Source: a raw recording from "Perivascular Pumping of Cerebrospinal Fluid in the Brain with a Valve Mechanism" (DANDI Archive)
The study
The authors image penetrating branches of the middle cerebral artery in living mice by two-photon microscopy, at 0 and 100 µm depth, and ask how arterial wall motion could affect cerebrospinal fluid in the spaces around these vessels. Air puffs to the whiskers are used to study functional hyperemia, the blood-flow response to neural activity.

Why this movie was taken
It is one of many recordings from several mice under this protocol, not chosen for what it shows, and may be uneventful. Female C57BL/6JRj mouse 312, 80 days old, recording 9, upper plane (0 µm). One grayscale panel: FITC dye in the blood makes vessel lumens bright, so their width reports vessel diameter; the wall and surrounding fluid are not labelled. The round profile near the centre is the penetrating artery in cross-section; other vessels lie around it. Baseline 0 to 30 s, air puffs 30 to 60 s (protocol timing), no stimulus 60 to 89 s. Raw imaging was about 113 frames/s; each of the 178 frames averages 57 (0.5 s), so heartbeat pulsation is not resolved. Contrast is fixed; motion and bleaching are uncorrected. Comb-like edges are a scan artefact. Scale is not recorded; the picture may be rotated or mirrored.

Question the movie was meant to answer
Does the artery's diameter change around whisker stimulation, and if so how and when?

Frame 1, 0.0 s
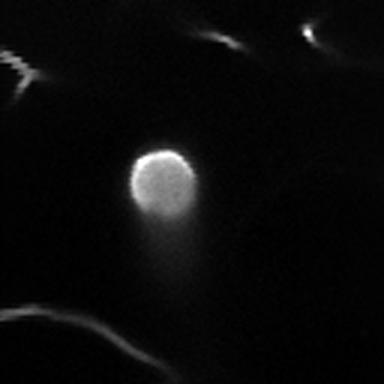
The penetrating artery carries blood from the brain surface into the cortex, and a ring of smooth muscle around its endothelium sets its width. That muscle normally holds a partial contraction, which is adjusted by blood pressure, brainstem arousal signals and local neural activity. In other work, active neurons, with contributions from endothelium and possibly astrocytes, release or relay dilators such as nitric oxide, prostaglandins and potassium. These relax the muscle within a second or two, and blood flow rises. The whisker puffs will probe this response. Because the wall borders a fluid-filled perivascular space, any widening or narrowing could also displace cerebrospinal fluid, although neither wall nor fluid is labelled here.

At the start of baseline the artery is open and perfused, its FITC-filled lumen nearly round. The dye is brighter along much of the margin than in the core, probably because red cells, which exclude it, crowd the centre and leave a plasma-rich layer at the wall. The haze spreading from one side suggests that the artery slants out of the focal plane there, making that edge less reliable for judging diameter. Much thinner vessels nearby, one of them branching, also carry dye. A single frame cannot show how much tone the muscle holds or whether it is steady.

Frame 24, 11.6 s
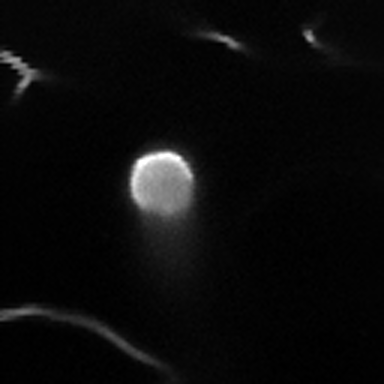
The artery narrows slightly before any whisker stimulus, so its smooth muscle is probably gaining a little tone. The lumen loses roughly 3% of its width, gradually after about the first 4 s. One side wall stays almost in place while the opposite wall and the sharp upper margin move inward. Neighbouring vessels shift far less than these margins, which argues against a sideways shift of the tissue.

In other work, cortical arteries constrict and relax spontaneously over about ten seconds, as calcium rises and falls in the muscle and arousal signals such as noradrenaline vary. This drift fits part of such a cycle, but one small excursion cannot establish an oscillation or its cause. The mouse settling after the recording begins could also let tone rise. A small vessel nearby brightens and dims repeatedly, perhaps from slight depth motion or changing red-cell content. Its rapid flicker does not follow the artery's gradual narrowing, although a slow focal shift across the slanted artery remains possible. Baseline diameter is therefore not perfectly constant.

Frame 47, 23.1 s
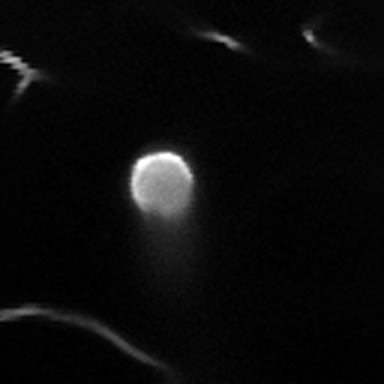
The artery narrows a little more and then holds steady, so its smooth muscle probably finishes gaining tone and keeps it nearly constant. The lumen loses about another 1-1.5% of its width by roughly 14.5 s, with the sharp upper margin still moving inward. It then varies by only about 1% to 23.1 s. Because it does not widen back toward its starting size, the earlier suggestion that the narrowing was part of a roughly ten-second cycle becomes weaker. A slow settling of tone, or a slower rhythm, fits as well.

The small neighbouring vessel stops flickering and stays dim and curved through most of this interval. Steadier red-cell traffic or a steadier depth could each explain that, so the calm in this vessel may accompany the calm in the artery without showing its cause. The blurred lower margin hardly moves, and the other vessels remain perfused and nearly in place. Any response to the puffs should be judged against this narrower, steadier state rather than the first frame.

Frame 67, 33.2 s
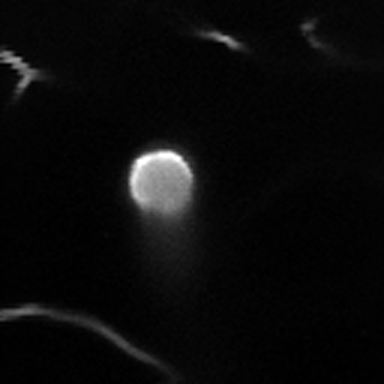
The artery starts to widen just after the whisker puffs begin, so its smooth muscle is probably relaxing as active neurons signal for more blood. The lumen keeps its baseline width through 31.7 s, then gains about 2-3% by 33.2 s. One side wall and the sharp upper margin move outward while the opposite side wall stays in place. The delay of roughly 2-3 s after the nominal puff onset is long for functional hyperemia: in awake mice, muscle calcium reached its early minimum at about 2.5 s and dilation peaked within 5 s of whisker puffs (PMC9780254). A slow response or a slightly late first puff would both fit.

The change is still small and only regains part of the width lost during baseline, so a spontaneous relaxation could look the same. One small neighbouring vessel dims and breaks up in the same step, perhaps because red cells pass through it or because the depth shifts slightly as the mouse moves. Such a shift could carry the slanted artery's upper margin outward, but it explains the gain in side-to-side width less well. Whether the widening continues will help separate these explanations.

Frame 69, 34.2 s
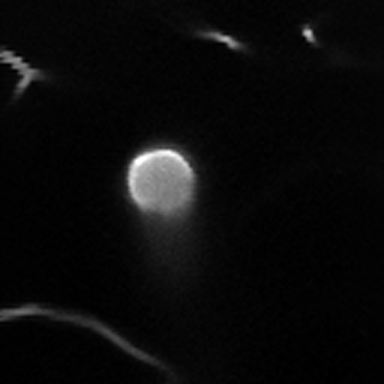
The artery keeps widening as the puffs continue, so its smooth muscle is probably relaxing further and letting blood pressure push the wall outward. The lumen gains roughly another 4-5% in one second, in two successive steps. Both side walls now move outward, whereas earlier only one did, and the sharp upper margin moves out about as far as the more mobile side wall. A sideways shift of the tissue would carry both side walls the same way, so this opposite movement supports true dilation.

Together with the earlier gain, the artery has more than recovered its baseline loss and is probably slightly wider than in the first frame. This makes functional hyperemia more likely than a simple return from the baseline narrowing, although a spontaneous or arousal-driven dilation could coincide with the puffs.

The small neighbouring vessel briefly becomes a compact spot, the artery's bright rim thins and its core dims, so a depth shift or a change in red-cell content may contribute. The other neighbours move far less than the artery's wall. The outward wall motion could be squeezing the perivascular space, but its fluid is not visible.

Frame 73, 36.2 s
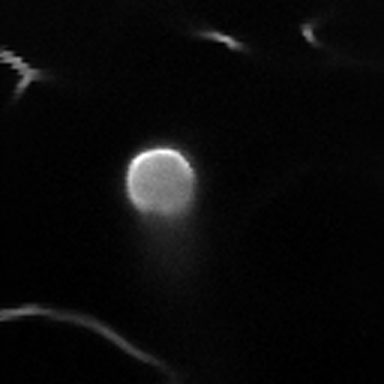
The artery reaches the top of its dilation and stops widening, so its smooth muscle is probably at a new balance between remaining tone and blood pressure. The lumen gains about 2-3% more width, nearly all of it by about 35.2 s, and then stays almost level to 36.2 s, close to a tenth wider than just before the puffs. The previously flattened upper shoulder moves outward and becomes more rounded. That fits pressure distending a relaxed wall, although a small change in the slanted vessel's depth could also alter its outline.

The lumen's core has dimmed by over a tenth since just before the puffs. More red cells, which exclude the dye, could do this, as could a depth change or absorption by blood in a wider vessel above. The small neighbouring vessel dims, returns as a compact spot and then becomes curved again, while the artery stays wide. This mismatch weakens depth motion as the main explanation for the dilation. The other vessels shift only slightly. The puffs are still running, about 6 s after onset, so the levelling does not reflect the end of stimulation; whether this is a plateau or a peak remains open.

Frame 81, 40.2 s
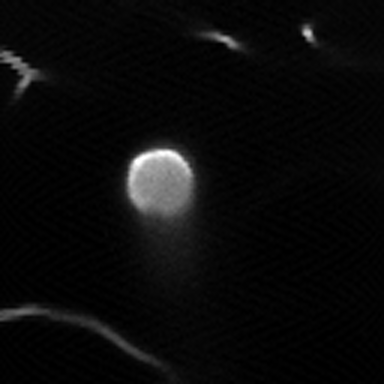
The artery stops widening and gives back a little of its dilation while the puffs continue, so its smooth muscle is probably regaining some tone. The lumen loses roughly 2-4% of its width over four seconds, in small gradual steps rather than the quick jumps of the widening. Both side walls edge inward, and the upper shoulder that had rounded out flattens again. The artery stays wider than it was just before the puffs.

This favours an early peak over a flat plateau. In other work, sensory responses adapt during repeated stimulation, so dilator release may be falling; constrictor signals or the muscle's own response to stretch could also contribute. These recordings cannot separate them.

The bright rim thickens and the blurred lower margin shifts slightly outward, so a small depth change may contribute. The small neighbouring vessel, however, alternates between a curve and a spot without following the gradual narrowing, and the other vessels hold position.

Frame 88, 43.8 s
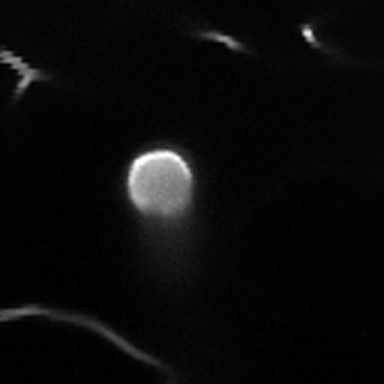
The artery keeps narrowing while the puffs continue, so its smooth muscle is probably still regaining tone. The lumen loses roughly another 3% of its width over 3.6 s. Both side walls edge inward and the sharp upper margin moves slightly down into the lumen, which a sideways tissue shift would not produce. Summing the earlier changes, more than half of the dilation is now gone, though the artery is probably still a little wider than just before the puffs.

The continued decline strengthens the reading of an early peak followed by partial recovery during stimulation. Adapting neurons or a fading arousal response to the first puffs would both fit, and neither is measured here.

The indentation in the blurred lower margin becomes clearer, and the small neighbouring vessel shows a longer tail. A slight depth change may therefore add to the apparent narrowing, although the other vessels stay in place. If the perivascular space had been squeezed, it could now be re-expanding, but this remains unseen.

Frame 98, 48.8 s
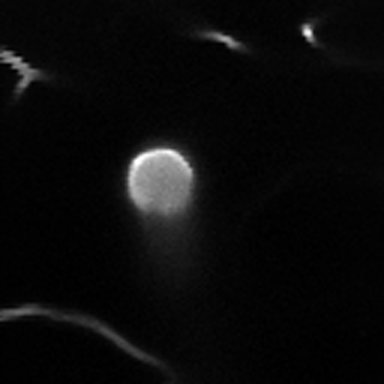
The artery narrows almost to its pre-puff width while the puffs continue, then abruptly widens again, so its smooth muscle probably first regains nearly all its tone and then loses some of it. The lumen loses about another 1% by 45 s and holds within 1-2% of its pre-puff width until about 47.3 s. It then gains roughly 3% by 48.8 s as both side walls edge outward, while the sharp upper margin moves out further and the upper shoulder becomes rounder.

The early dilation therefore nearly runs its course during stimulation instead of settling at a clear plateau. The new widening builds over several successive frames at a speed not far from the first, which makes measurement noise an unlikely cause. A renewed neural response, movement or a change in arousal, or a spontaneous swing in tone would each fit; in awake animals, small body and facial movements drive much of the spontaneous vascular signal (PMC8802326).

The blurred lower margin shifts slightly inward while the upper one moves out, and the bright rim dims, so a small shift of the slanted artery may contribute. The small neighbouring vessel flickers throughout without matching the artery's width frame by frame. Whether this widening continues remains open.

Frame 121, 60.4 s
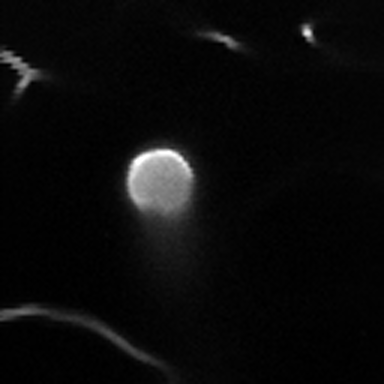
The artery dilates in two further waves before the puffs end, so its smooth muscle probably alternates between losing and regaining tone rather than holding one level. The widening that had begun by 48.8 s gains only about 1% more, peaks near 49.5 s and falls back by about 2% near 52 s. The lumen then widens by about 4% to a broader peak at roughly 54-56 s, as the side walls spread. At that point it is about 7-8% wider than before the puffs, or around four fifths of the first peak. It eases back to about 5% by 60.4 s.

Stimulation is therefore accompanied by recurring dilation rather than one early peak and a steady, lower plateau. Under 30 s of whisker puffs, penetrating arterioles in other awake mice showed an early dilation and a later, growing one, the later phase supported by astrocyte calcium (PMC9780254). The larger wave near 55 s could be such a late phase. Movement, arousal or spontaneous oscillation in tone could equally produce repeated waves, and none is measured here.

The neighbouring vessels shift only slightly, while the artery's lower margin sits a little inward, so a small displacement may add to the upper margin's motion. The puffs have only just ended, too recently to show whether the remaining dilation depends on them.

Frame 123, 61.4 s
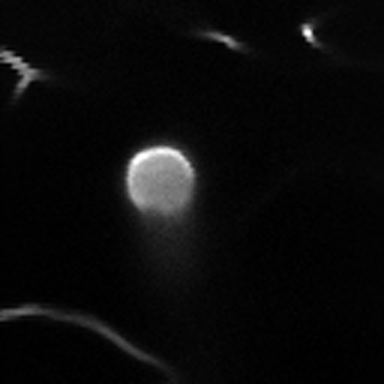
The artery widens again just after the puffs end instead of relaxing back toward baseline, so its smooth muscle is probably losing tone once more, as it did in the earlier waves. Little changes until 60.9 s, when only the upper margin has begun to move. By 61.4 s the two side walls sit about 2-3% farther apart, and the sharp upper margin has moved outward and become rounder, as it did during the first dilation.

Continued dilator release cannot easily explain a sudden step at this moment. A neural response to the puffs stopping, an arousal change or movement by the mouse, or another swing of the fluctuation already seen during the puffs would each fit, and none is measured here. In other awake mice, whisker puffs prompted running at both their onset and their offset (PMC9780254), so movement is a serious candidate.

The upper margin moves more than the side walls, while the blurred lower margin stays put. Part of the change could therefore be a depth shift across the slanted artery, although the neighbouring vessels move far less than the wall. The next seconds will show whether the widening lasts.

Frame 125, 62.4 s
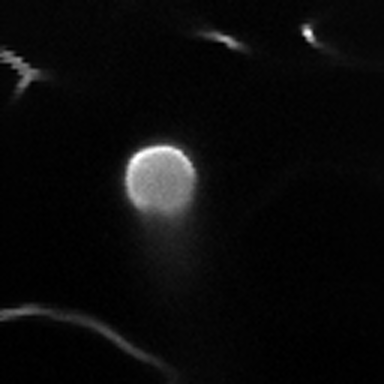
The artery keeps widening after the puffs stop, so its smooth muscle is probably still losing tone and yielding to blood pressure. The lumen gains roughly another 3% over one second, in two successive steps, with both side walls and the upper margin moving outward by similar amounts. Added to the step at 61.4 s, this makes about 6% in 1.5 s, similar in speed to the steep part of the first dilation. The artery is now about 11% wider than just before the puffs, wider than at any earlier moment.

The previous note's concern about a depth shift now weakens: the side walls spread, the blurred lower margin stays put, and the other vessels move far less than the artery's wall. The small neighbouring vessel also lengthens its faint tail, whereas it shrank to a spot during the first dilation, so the two widenings share no consistent change in that vessel. The bright rim does thin, so a small contribution remains possible.

An offset response, arousal, movement or spontaneous relaxation all still fit. Renewed squeezing of the perivascular space is plausible but unseen.

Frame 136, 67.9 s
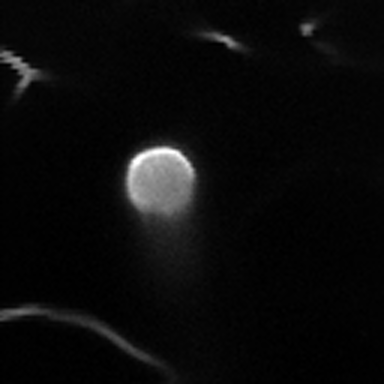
The artery reaches its widest point and then starts to narrow, so its smooth muscle probably finishes relaxing and begins regaining tone. The lumen gains only about 1% more width by 64.4-65 s, reaching about 12% above its pre-puff width. It then loses roughly 3-4% by 67.9 s, ending narrower than at 62.4 s. Both side walls and the sharp upper margin move inward, which a sideways tissue shift would not produce.

The post-puff dilation has therefore peaked about 4-5 s after the puffs end, much as the first peaked about 5-6 s after onset. A brief neural or arousal response to the puffs stopping would fit this resemblance, but so would movement or a spontaneous swing in tone, particularly since other waves rose while the puffs were running.

The small neighbouring vessel keeps a curved shape as the artery begins narrowing, then alternates between a spot and a faint curve by 67.9 s, so it does not follow the steadier decline. The bright rim regains some brightness, so depth motion could contribute a little to the last step.

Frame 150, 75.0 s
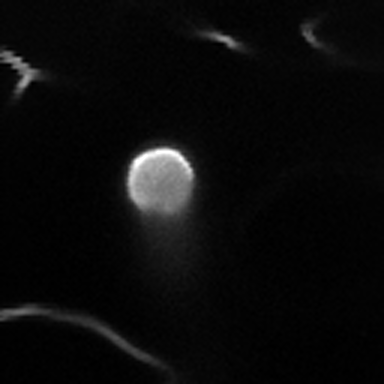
The artery pauses, widens slightly and then resumes narrowing, so its smooth muscle is probably regaining tone with one brief interruption. The side-to-side width stays nearly level until about 71 s, but the sharp upper margin and shoulder move out again between about 68.5 and 71 s, a small bump rather than a new full dilation. From 71 s both side walls move inward, the upper margin moves down into the lumen and its shoulder flattens, leaving the lumen roughly 3% narrower than at 67.9 s. The dilation built up in a few seconds but is taking longer to decay, as the first one did.

The artery is now back near its width at the end of the puffs, still about 5-6% wider than just before they began. Fading dilator influence fits, as does the decline of a spontaneous or arousal-driven swing. The bump could be a small renewed relaxation or a slight displacement of the slanted artery, since it appears mainly at the upper margin.

The small neighbouring vessel repeatedly switches between spot and curve without tracking this slow trend, and the other vessels shift only slightly, so depth motion is not the simplest explanation for the decline.

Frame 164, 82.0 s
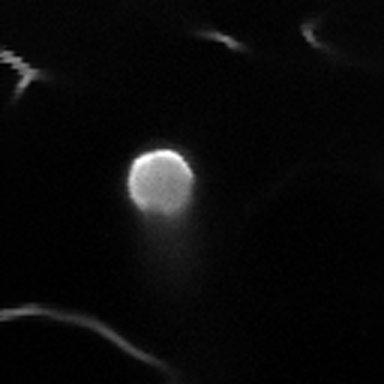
The artery's narrowing slows further, so its smooth muscle has probably regained most of the tone lost in the post-puff dilation and is settling. The side walls come about 1.5% closer together over these 7 s. The sharp upper margin moves inward by roughly 2-3% of the lumen's width, mostly before about 80 s, and its shoulder flattens further.

The blurred lower margin stays in place while the upper one moves toward it, so a little remaining constriction explains this better than a bodily shift of the artery, although a slight depth change could still alter the outline. The other vessels shift only slightly, and the small flickering one again switches between spot and curve without matching.

No further dilation follows in this interval, unlike the repeated waves during and just after the puffs. That fits activity or arousal quietening once the stimulus is over, though about 20 s without stimulus is too short to exclude a slow rhythm in tone.

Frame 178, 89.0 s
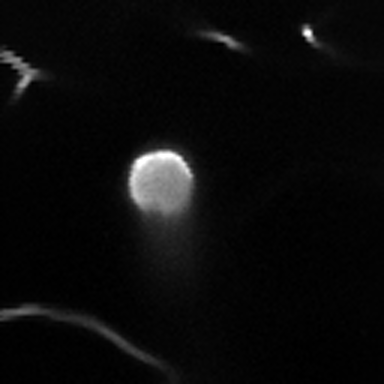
The artery stays close to the level it settled at after the post-puff dilation, so its smooth muscle is probably holding nearly steady tone. The side walls end about 1-1.5% closer together and the sharp upper margin slightly lower, with no abrupt step, so this may be the last of the slow constriction. The rim thickens and the blurred lower indentation changes shape, so a small depth shift could also contribute; the other vessels shift little. The lumen is still about 2-3% wider than just before the puffs, and slightly narrower than in the first frame.

Across the recording, the artery narrows slightly during baseline, dilates within seconds of puff onset, and narrows almost back while the puffs continue. It then dilates in two smaller waves before the puffs end and most strongly just after. The first response fits functional hyperemia. The later waves could reflect renewed neural drive, arousal, movement or spontaneous relaxation, with an offset response as a further possibility for the last and largest. One trial cannot separate these. Each dilation could displace perivascular fluid, but that remains unseen.

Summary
The penetrating artery's smooth muscle probably sets its width by balancing tone against blood pressure. In other work, active neurons send dilator signals that relax this muscle and raise blood flow. Here the FITC-filled lumen narrowed by about 4-5% over the first 15 s, then stayed nearly steady until the puffs. It began widening by 33.2 s, 2-3 s after nominal puff onset, and peaked at about 35-37 s, almost a tenth wider than just before the puffs. While the puffs continued, it narrowed to within 1-2% of its pre-puff width by 45-47 s. It then widened in two further waves, to about 5-6% near 49.5 s and 7-8% at 54-56 s, and stood at about 5% when the puffs ended.

At 61.4 s the artery widened again and reached its maximum, about 12% above pre-puff width, at 64-65 s. It then narrowed, with a brief bump of the upper margin near 70 s. By 89.0 s it was 2-3% wider than before the puffs and about 2% narrower than in the first frame. The two largest dilations built up faster than they decayed. They could have displaced perivascular fluid, but neither fluid nor wall is labelled.

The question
The movie answers this partly. It shows clearly that diameter changes around stimulation. The artery dilates soon after onset (33.2-36.2 s), nearly recovers during the puffs (to 45-47 s), dilates twice more before they end (47.8-49.8 and 52.8-56 s), and dilates most strongly just after (61.4-65.4 s). The side-to-side width grows while neighbouring vessels move far less than the wall, so sideways tissue shift is unlikely to explain this.

The cause is less clear. The first dilation fits functional hyperemia: in four other recordings under this protocol, including two from this mouse, the artery also begins widening at about 33-34 s. The later waves come at different times in those recordings, so they are less tightly tied to the stimulus. The artery also drifted before stimulation, and neural activity, arousal and movement were not measured. Depth shifts of the slanted artery may alter the percentages. Heartbeat pulsation is not resolved.

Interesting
1. The post-puff dilation was the largest of the recording, about 12% against almost 10% for the first. It could be a neural offset response, arousal or movement; in other awake mice whisker puffs prompted running at onset and offset (PMC9780254). Two other recordings from this mouse show no comparable dilation at that time, which argues against a reliable offset response. I am confident of the widening, unsure of the cause. Repeated trials with varied puff duration, pupil and movement tracking, and neuronal calcium imaging would test it.

2. The wall moved unevenly. At 62.4 s the sharp upper margin and one side wall lay much farther out than before the puffs, the other side wall lay only slightly farther out, and the blurred lower margin sat slightly inward. The artery may be more firmly supported on some sides, making fluid displacement lopsided, or its slant or a small displacement may hide motion there. Confidence is low; fast volumetric imaging with labelled wall and fluid would distinguish these.

3. The dye signal in the lumen's core fell by over a tenth as the artery dilated and partly recovered as it narrowed, while the bright rim thinned. More red cells in the wide artery would exclude dye, but blood in a wider vessel above could absorb light, and slant or depth could mimic the effect. The dimming recurs in most of the other recordings. I am confident of the dimming and unsure of the cause; labelled red cells with velocity line scans at several depths would test it.

